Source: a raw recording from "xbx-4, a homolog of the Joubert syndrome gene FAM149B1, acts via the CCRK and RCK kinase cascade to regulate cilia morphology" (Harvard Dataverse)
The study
The authors study xbx-4, the worm homolog of the Joubert syndrome gene FAM149B1, and its relation to ciliary kinases, including DYF-18 (the worm CCRK kinase). The collection has live GFP time-lapses of sensory cilia in wild type and dyf-18 mutants, made for kymographs and particle velocity measurements. All recordings were deposited, including those filed as not moving or discarded; which group this one belongs to is not stated.

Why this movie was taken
It is one dyf-18 mutant recording of the cilia of the AWA olfactory neuron, in the head of a live worm. Grey is XBX-4::GFP, expressed from a gpa-4-derived AWA promoter (promoter and tag order inferred from the file name). Dendrites and tissue autofluorescence may also appear. Single plane, one channel (488 nm), 200 frames, 0.301 s apart, 0 to 59.9 s; 512 x 512 px, 0.133 µm per pixel. No stimulus is recorded; age, immobilisation and body orientation are unknown. Light smoothing, fixed contrast with gamma 0.5, no bleach correction; the brightest spots may clip. The stack was probably motion-aligned, so moving black edges and whole-image jumps or rotations can be artefacts.

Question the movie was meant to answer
Where is XBX-4::GFP in AWA cilia of a dyf-18 mutant, and does any of it move along them during the recording?

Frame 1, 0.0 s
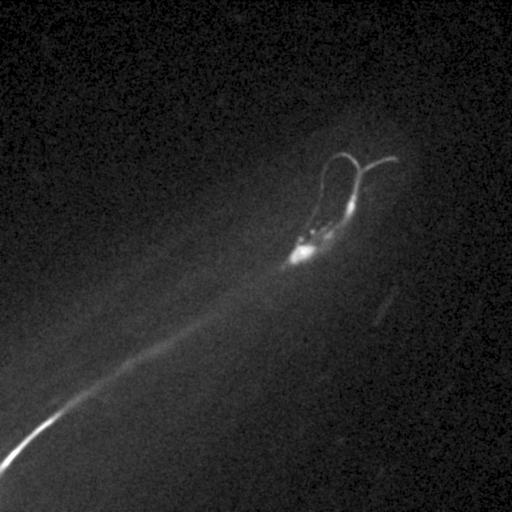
AWA is an olfactory neuron that sends a dendrite to the nose, where its cilium holds the receptors for attractive odours such as diacetyl. In wild-type worms this cilium normally branches into a fine arbor within the amphid sheath glia. Proteins enter at the ciliary base, and intraflagellar transport motors carry cargo along axonemal microtubules. In other work, DYF-18/CCRK and its relative DYF-5/MAK restrain cilium length and shape branching, partly through microtubule stability. Here DYF-18 is mutant, and the recording asks where XBX-4::GFP resides and whether it travels.

XBX-4 is already both in the dendrite and throughout the visible cilium. It shines most in the sharply focused dendrite stretch nearest the cell body and in a swelling at the dendrite's end, probably the ciliary base or periciliary compartment, with small puncta nearby that could be vesicles or branch fragments. The cilium leaves this base, brightens at a second swelling, then forks into a short distal branch of about 5 µm and a branch about three times as long that curls back toward the base. That sparse, looping form fits disturbed ciliary architecture, though one plane may miss branches and there is no wild type beside it. The dendrite's dim middle stretch probably lies out of focus rather than lacking protein. One frame cannot distinguish transported XBX-4 from diffusing or anchored protein.

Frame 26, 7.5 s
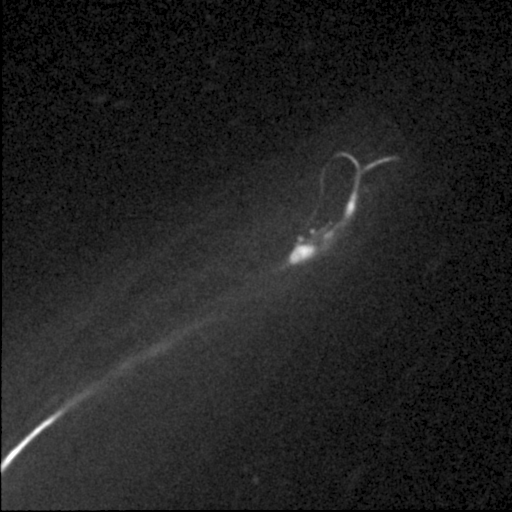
AWA carries XBX-4 outward along both branches of its cilium while the cilium itself holds still. One packet crosses most of the short branch in about 6 s, and from about 1 to 5 s another covers 3 µm in the limb of the returning branch that runs down toward the base. Both travel at about 0.7 to 0.75 µm/s. They run away from the fork, in different directions across the head, so drift of the worm cannot explain them. In other *C. elegans* cilia, intraflagellar transport of dynein light chains runs outward at 0.75 to 0.79 µm/s in the middle segment (PMC3112216), so XBX-4 probably rides these trains. The packets add only about a tenth to the local signal, so most XBX-4 in the branches forms a continuous background that could be diffusing or bound.

The basal pool, the second swelling and the nearby puncta hold position. The pool and swelling lose about a sixth of their signal while the short branch brightens, more probably a focus shift plus bleaching than protein moving between them. Neither branch visibly grows, retracts or bends. Faint streaks drifting outside the head are not AWA cargo.

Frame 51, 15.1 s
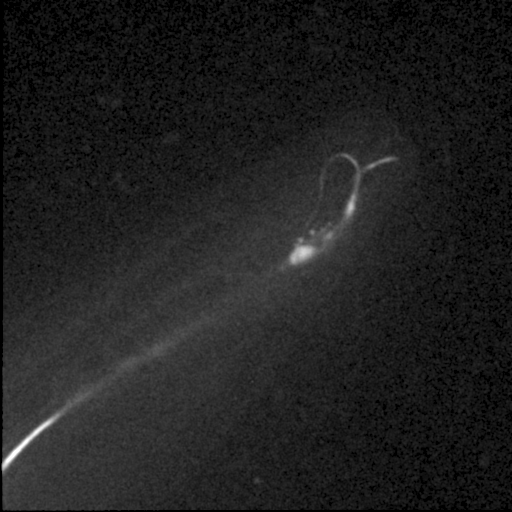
AWA keeps sending XBX-4 outward. A packet enters the short branch and covers about 3 µm by 11 s at 0.7 µm/s, and between about 6 and 14 s another travels 6 µm along the returning branch, round its arc, at 0.75 µm/s. A third moves through the limb near the base. Changing patches in the returning branch are therefore at least partly cargo moving in one direction, away from the fork. No comparable traffic comes back. Retrograde trains in other worm cilia run at about 1.1 to 1.35 µm/s (PMC3112216), and here they may carry too little XBX-4 to show.

No packet can be followed from the base to the fork, where the shaft is thicker and its background higher, so entry of XBX-4 into the cilium is not seen. The puncta beside the base keep their places, which makes freely travelling vesicles less likely. They are more probably docked vesicles or pieces of membrane or branch crossing the focal plane. Neither branch clearly changes length, so any remodelling in this mutant is too slow to see over 15 s.

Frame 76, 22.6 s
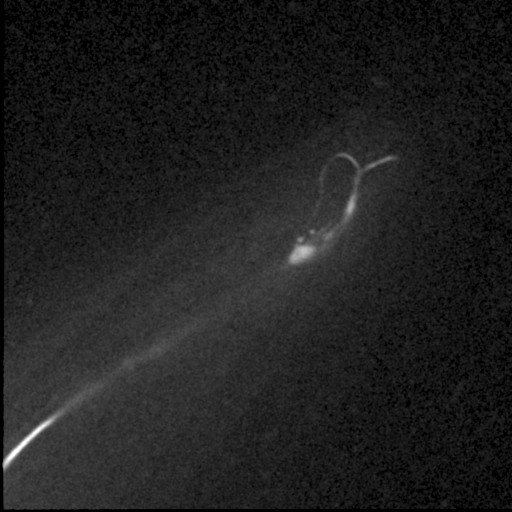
AWA continues to move XBX-4 outward on both branches. In the short branch a packet sets out near 18 s and has covered most of the way to the tip by 22.6 s, and in the returning branch two packets follow one another at 0.7 to 0.75 µm/s, one rounding the arc and one already in the limb near the base. At this speed a train crosses the roughly 5 µm short branch in about 7 s. XBX-4 nevertheless does not build up at that tip, so arriving protein probably leaves by diffusion or as faint return traffic, or each delivery is small beside the standing pool.

The basal pool and the swelling before the fork each lose nearly a fifth of their signal in this interval while the short branch stays bright. Packets this slight could hardly drain a pool that large, so bleaching and a focus shift are likelier than export. The main puncta beside the base stay put, while a fainter one becomes hard to see without a traceable path, more likely a focus change than vesicle fusion or departure.

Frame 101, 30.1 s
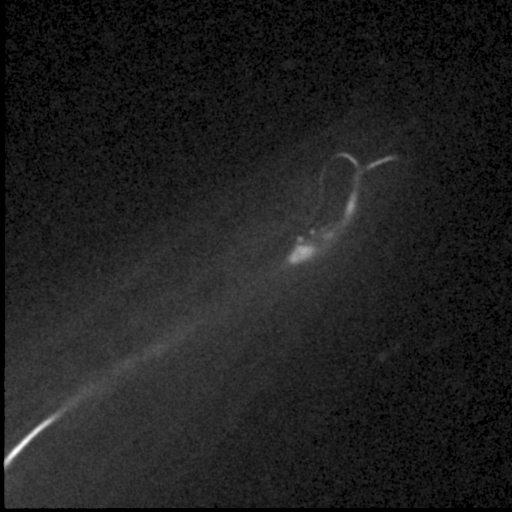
AWA is still exporting XBX-4 along both branches halfway through the recording. One packet rounds the arc of the returning branch and goes on toward the base, covering about 6 µm at 0.75 µm/s. On the short branch a strong one leaves the fork near 27 s and is about halfway to the tip at 30.1 s. The direction is again outward only.

Other changes look like a shift in focus plus bleaching. The link between the fork and the short branch thins gradually with small flickers, the lower part of the returning branch fades, and the swelling before the fork loses about a fifth of its signal, while the short branch beyond the link stays bright. The link is probably leaving the focal plane, since cargo still appears beyond it. No compartment brightens to match the losses, as net movement of XBX-4 from one to another would predict.

The two clearest puncta beside the base again stay put. After 30 s, this favours docked or structural membrane over freely moving vesicles, without showing whether their molecules turn over.

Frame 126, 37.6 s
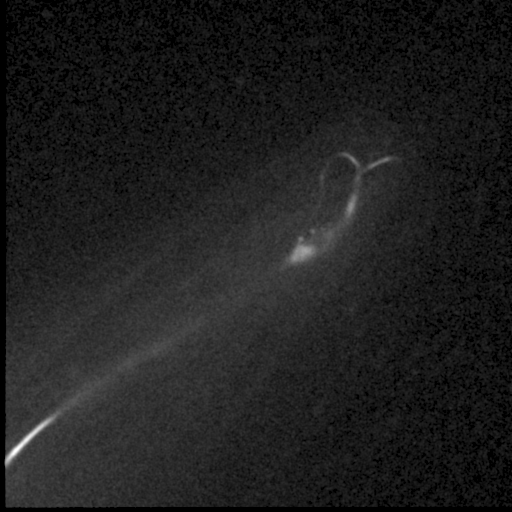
AWA keeps trafficking XBX-4 outward. The packet that was halfway along the short branch reaches its outer part by about 33 s, and another passes along the returning branch at about 0.7 µm/s, more faintly now that this branch is dimming. The link between the fork and the short branch does not truly recover. It stays faint on average and flickers slightly brighter near 37.6 s, possibly as cargo enters the branch. Continuing delivery of packets beyond it shows that the branch is still connected.

The segment just beyond the base blurs and part of the returning branch's arc fades while the short branch holds its brightness. Such unequal changes in neighbouring stretches fit a slight tilt or focus shift on top of bleaching better than XBX-4 moving between them.

The dendrite's sharp stretch looks smooth, with no distinct XBX-4 carriers travelling toward the base. This could mean a largely soluble or evenly spread pool that reaches the cilium by diffusion, although bright, partly clipped signal could hide small vesicles. The two clear puncta beside the base remain docked or structural in appearance.

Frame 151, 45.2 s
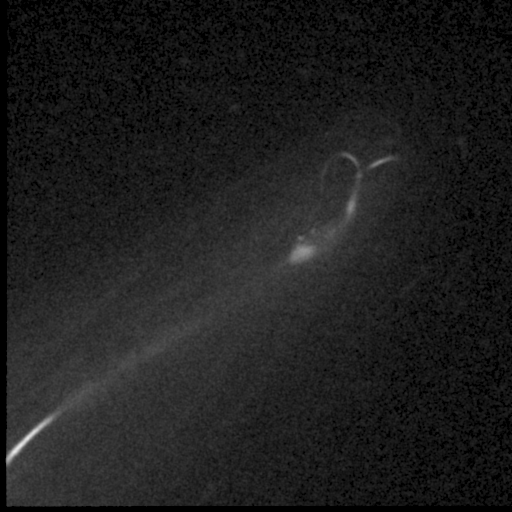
AWA still moves XBX-4 out along the returning branch, where a packet leaves the fork near 41.5 s and covers about 3.5 µm by 45 s at 0.8 µm/s. On the short branch the streaks are too weak in this interval to call a direction, and neither tip clearly advances or retracts. The link to the short branch grows fainter again, continuing a slow fade that fits the link leaving focus. Meanwhile a small spot of XBX-4 sharpens on the shaft just below the fork as its surroundings dim, more probably a structure coming into focus than an arriving train, because it lingers where trains pass in a second or two.

The basal pool, the swelling before the fork and the bright dendrite all dim by roughly a fifth, with no matching gain elsewhere. Bleaching, perhaps with some defocus, explains this more simply than export. Fresh XBX-4 from the cell body, outside this view, would probably need minutes to diffuse this far, so lack of recovery does not mean the protein is anchored. The puncta beside the base also fade without a traceable departure, so their continued presence is now weaker evidence for docking.

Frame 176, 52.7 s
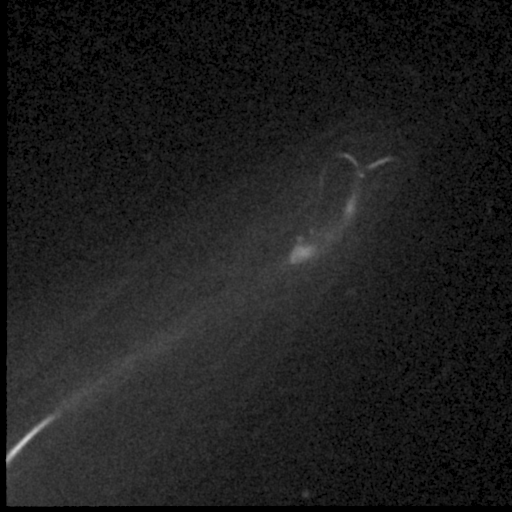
AWA continues outward XBX-4 transport on both branches. A packet leaves the fork along the returning branch near 49 s at roughly 0.85 µm/s, another is moving in the limb beyond the arc, and one runs toward the short branch's tip between about 45 and 49 s. Trains thus still run late in the recording, although bleaching and defocus make them harder to see.

The returning branch's outer arc and the stretch just below the fork grow fainter, leaving a small bright spot of XBX-4 beside the fork. The spot creeps about 0.4 µm sideways, toward the short branch's side, at about 0.05 µm/s, more than ten times slower than the packets and across the shaft rather than along it. That fits an oblique piece of branch or membrane crossing a drifting focal plane better than a train, although a small bound pool is possible.

The short branch roughly keeps its length and much of its brightness, so the fading is uneven, as a tilt or focus shift would produce. The dendrite also dims, consistent with continued bleaching. The puncta beside the base are softer but still recognisable in nearly the same places, modestly supporting docked or structural membrane over departing vesicles.

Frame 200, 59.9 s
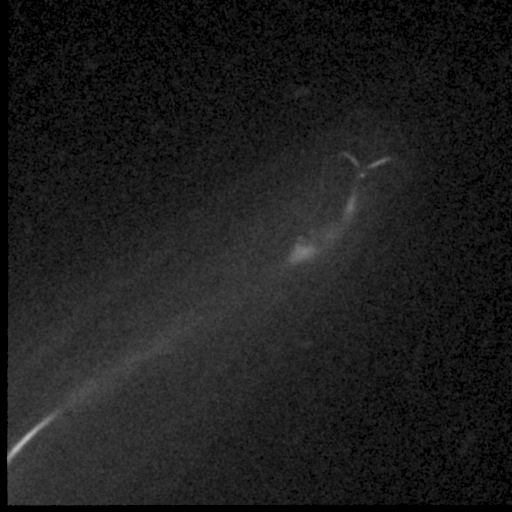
AWA ends the minute with XBX-4 in the compartments where it began and still moving outward. Two packets can be followed on the returning branch until about 56 s, after which they are too faint to trace, and motion on the short branch is only marginally detectable. The spot beside the fork now holds its place and so is not a moving train. An in-focus piece of branch or membrane, or a small bound pool, remains possible.

The returning branch's arc is nearly lost at 59.9 s, while the short branch keeps its place and approximate length, so local defocus on top of bleaching is likelier than retraction. The puncta blur into the base, leaving their fate unresolved.

Over the minute, this dyf-18 mutant cilium holds a standing pool of XBX-4 along its length and sends small packets away from the fork along both branches at about 0.7 to 0.75 µm/s. That matches outward intraflagellar transport in other worm cilia (PMC3112216), so XBX-4 can evidently travel without normal DYF-18. Return traffic and entry from the base were not resolved. Without a matching wild type, neither the transport rate nor the looping shape can be assigned to DYF-18 loss.

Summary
AWA detects attractive odours through a cilium at the end of its dendrite. Proteins enter this cilium at its base, then spread by diffusion or ride motors along microtubules. Other work links DYF-18 to cilium length and branching through microtubule stability. In this dyf-18 mutant, XBX-4 fills the dendrite and visible cilium from 0 s. It is strongest in the in-focus dendrite stretch nearest the cell body, the probable base and a swelling before the fork. A short branch runs outward from the fork, and a branch about three times as long curls back toward the base.

This arrangement persists for 59.9 s, and small packets of XBX-4 run outward along both branches through most of the recording at about 0.7 to 0.75 µm/s. They add only about a tenth to the local signal, so most XBX-4 there is a standing pool, diffusing or anchored. No return traffic is resolved, and neither branch clearly grows or retracts. The link to the short branch fades gradually. The basal pool falls to about a quarter of its starting signal while the middle of the short branch ends about as bright as it began, so focus drift plus bleaching explains the losses better than XBX-4 leaving. A spot beside the fork sharpens after about 40 s and creeps sideways far too slowly to be a train.

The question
This movie largely answers the question. XBX-4::GFP is in the dendrite, a bright pool at the probable base, the pre-fork swelling and both visible branches, best seen at 0.0 s. Some of it moves: packets travel away from the fork on both branches, clearest from 0 to 33 s and traceable on the returning branch to about 56 s. Examples are the short branch at 18 to 24 s and 27 to 33 s, and the returning branch at 21 to 32 s. The speed matches outward intraflagellar transport in the middle segment of other worm cilia, 0.75 to 0.79 µm/s (PMC3112216), so XBX-4 is probably cargo of those trains and does not need normal DYF-18 to move. Other dyf-18 recordings in the same collection show outward motion too, at about 0.8 µm/s in one and 0.45 µm/s in another. Movement between base and fork was not resolved, and weak return traffic could be missed. Two wild-type recordings gave no readable movement, so no effect of DYF-18 on transport can be assigned.

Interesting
XBX-4 trains run far into both branches. In wild-type AWA, movement of the transport protein OSM-6 was seen in the primary stalk and only very rarely in thin branches (PMC11593760). These mutant branches may therefore be stalk-like, with an axoneme that supports trains, or XBX-4 may simply be easier to see. I am confident of the movement, not of its cause. Two-colour imaging of XBX-4 with OSM-6 in wild type and mutant would decide.

The longer branch curls back toward the base. Two other dyf-18 recordings also show strongly curled cilia and a third a hooked tip, so the shape may belong to the mutant. Altered microtubules or confinement by sheath glia could cause it. Z-stacks of wild type, mutant and rescued mutant, with tubulin and glial markers, would test both.

XBX-4 brightens in a second swelling roughly 9 µm beyond the pool I called the base. It could be a wider compartment, a binding site or the true ciliary base, making the first pool dendritic. My confidence in its identity is low. Transition-zone and membrane markers would place it.

Puncta sit beside the first pool and keep their places while they can be seen. They could be docked vesicles, branch fragments or membrane shed into glia, as reported for the periciliary membrane of other *C. elegans* ciliated neurons (PMC8492061). AWA-membrane and glial markers, plus electron microscopy, would decide.

